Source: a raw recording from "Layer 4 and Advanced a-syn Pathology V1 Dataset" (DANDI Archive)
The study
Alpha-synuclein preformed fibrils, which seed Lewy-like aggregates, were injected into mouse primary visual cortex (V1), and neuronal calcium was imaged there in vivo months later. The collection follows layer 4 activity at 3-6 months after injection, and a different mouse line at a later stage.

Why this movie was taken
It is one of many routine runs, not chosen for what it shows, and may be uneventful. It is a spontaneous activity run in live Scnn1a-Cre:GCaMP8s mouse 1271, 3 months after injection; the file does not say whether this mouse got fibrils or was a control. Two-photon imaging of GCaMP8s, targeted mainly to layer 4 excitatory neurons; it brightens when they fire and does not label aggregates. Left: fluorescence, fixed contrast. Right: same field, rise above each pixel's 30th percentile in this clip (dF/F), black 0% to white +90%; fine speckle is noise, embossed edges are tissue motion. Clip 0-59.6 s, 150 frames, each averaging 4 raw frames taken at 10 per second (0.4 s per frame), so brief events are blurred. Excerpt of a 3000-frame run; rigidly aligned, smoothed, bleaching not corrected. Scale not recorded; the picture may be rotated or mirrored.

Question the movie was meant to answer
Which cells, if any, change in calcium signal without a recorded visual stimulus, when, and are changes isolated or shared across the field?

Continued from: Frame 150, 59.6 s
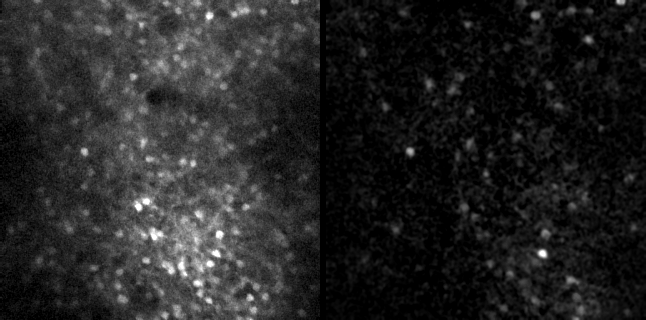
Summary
Layer 4 excitatory neurons in V1 normally relay thalamic input and excite one another, while inhibition keeps firing sparse. Spiking admits calcium and GCaMP8s brightens. Throughout this minute, small, changing sets of neurons were active among mostly quiet neighbours. Some rises were brief, such as the cell above the vessel-like gap at 14.8-16.0 s. Others lasted seconds, probably through repeated spiking: a lower-left neuron at 24.4-27.6 s after a first burst at 22.4 s, a neuron left of centre from 31.6 s, and a lower-right neuron from 48.8 s to the end with a brief weakening. Onsets sometimes clustered, as in lower cells at 28.8 s, a mid-field band at 42.8 s and upper neurons at 45.6 s, but the cells faded at different rates. Diffuse fluorescence, probably neuropil plus out-of-focus cells, also swelled across the whole field at 30.8-31.6 s and, more strongly, at about 41.6-46 s, both while the tissue was moving. An abrupt 13% dimming at 2.8-3.2 s was probably optical or axial. The clip ended at 59.6 s with much the same sparse pattern, and no field-wide burst of cells appeared.

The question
The movie answers partly. It shows clearly that scattered neurons change calcium without a recorded stimulus, at staggered times: compare the different active sets at 0.0, 16.8, 32.8, 43.6 and 59.6 s. The strongest changes are compact and cell-specific. Measured against their own surroundings, about 11 of some 290 sites were active at a typical moment and at most 21, no more than expected if each kept its own independent timing. So most strong activity is isolated. The shared part is the diffuse swell, best seen at 42.8 and 44.0 s. At 42.8 s the vessel-like gap brightened too, pointing to scattered light or focus; at 44.0 s it hardly did, which fits neuropil better. Movement could also mark arousal, but in darkness most V1 excitatory neurons, including layer 4, did not respond to running (PMC5030095), and behaviour was not recorded here. Averaging to 0.4 s hides fine synchrony, and the 30th-percentile baseline can hide steady firing. Fibril-seeded mice showed more spontaneous activity and synchrony in somatosensory layer 2/3 at nine months (PMC8643497), but this mouse's treatment is unknown, so nothing here can be attributed to alpha-synuclein.

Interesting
1. Near-touching neurons can differ sharply. In the bright pair left of centre, one cell is strongly raised at 32.8 and 43.6 s while its partner is not, and at 15.6 s the roles are reversed. This could reflect different inputs or excitability. I am fairly confident of the difference, not its cause. Neuropil-corrected traces from the full run, then visual tuning or paired patch recordings, would test it.

2. Two upper-right neighbours are active together at about 32.4-34 and 42-46 s, but one of them is also raised alone, as around 5-12 s and 37-41 s. Any shared input is therefore only part of their drive, and calling them an ensemble would be premature. Correlations across all 3000 frames, compared with time-shifted controls, would test it, with arousal and axial motion measured in new recordings.

3. Some neurons stay raised for several seconds while others fade within one or two. Sustained drive, intrinsic excitability, slow calcium clearance or, during movement from about 25 to 33 s, a shifted focal plane could explain this. I am confident durations differ, but only moderately that prolonged spiking is responsible. Simultaneous electrical recording and imaging would separate these, and comparing known fibril and control mice would show whether pathology matters.

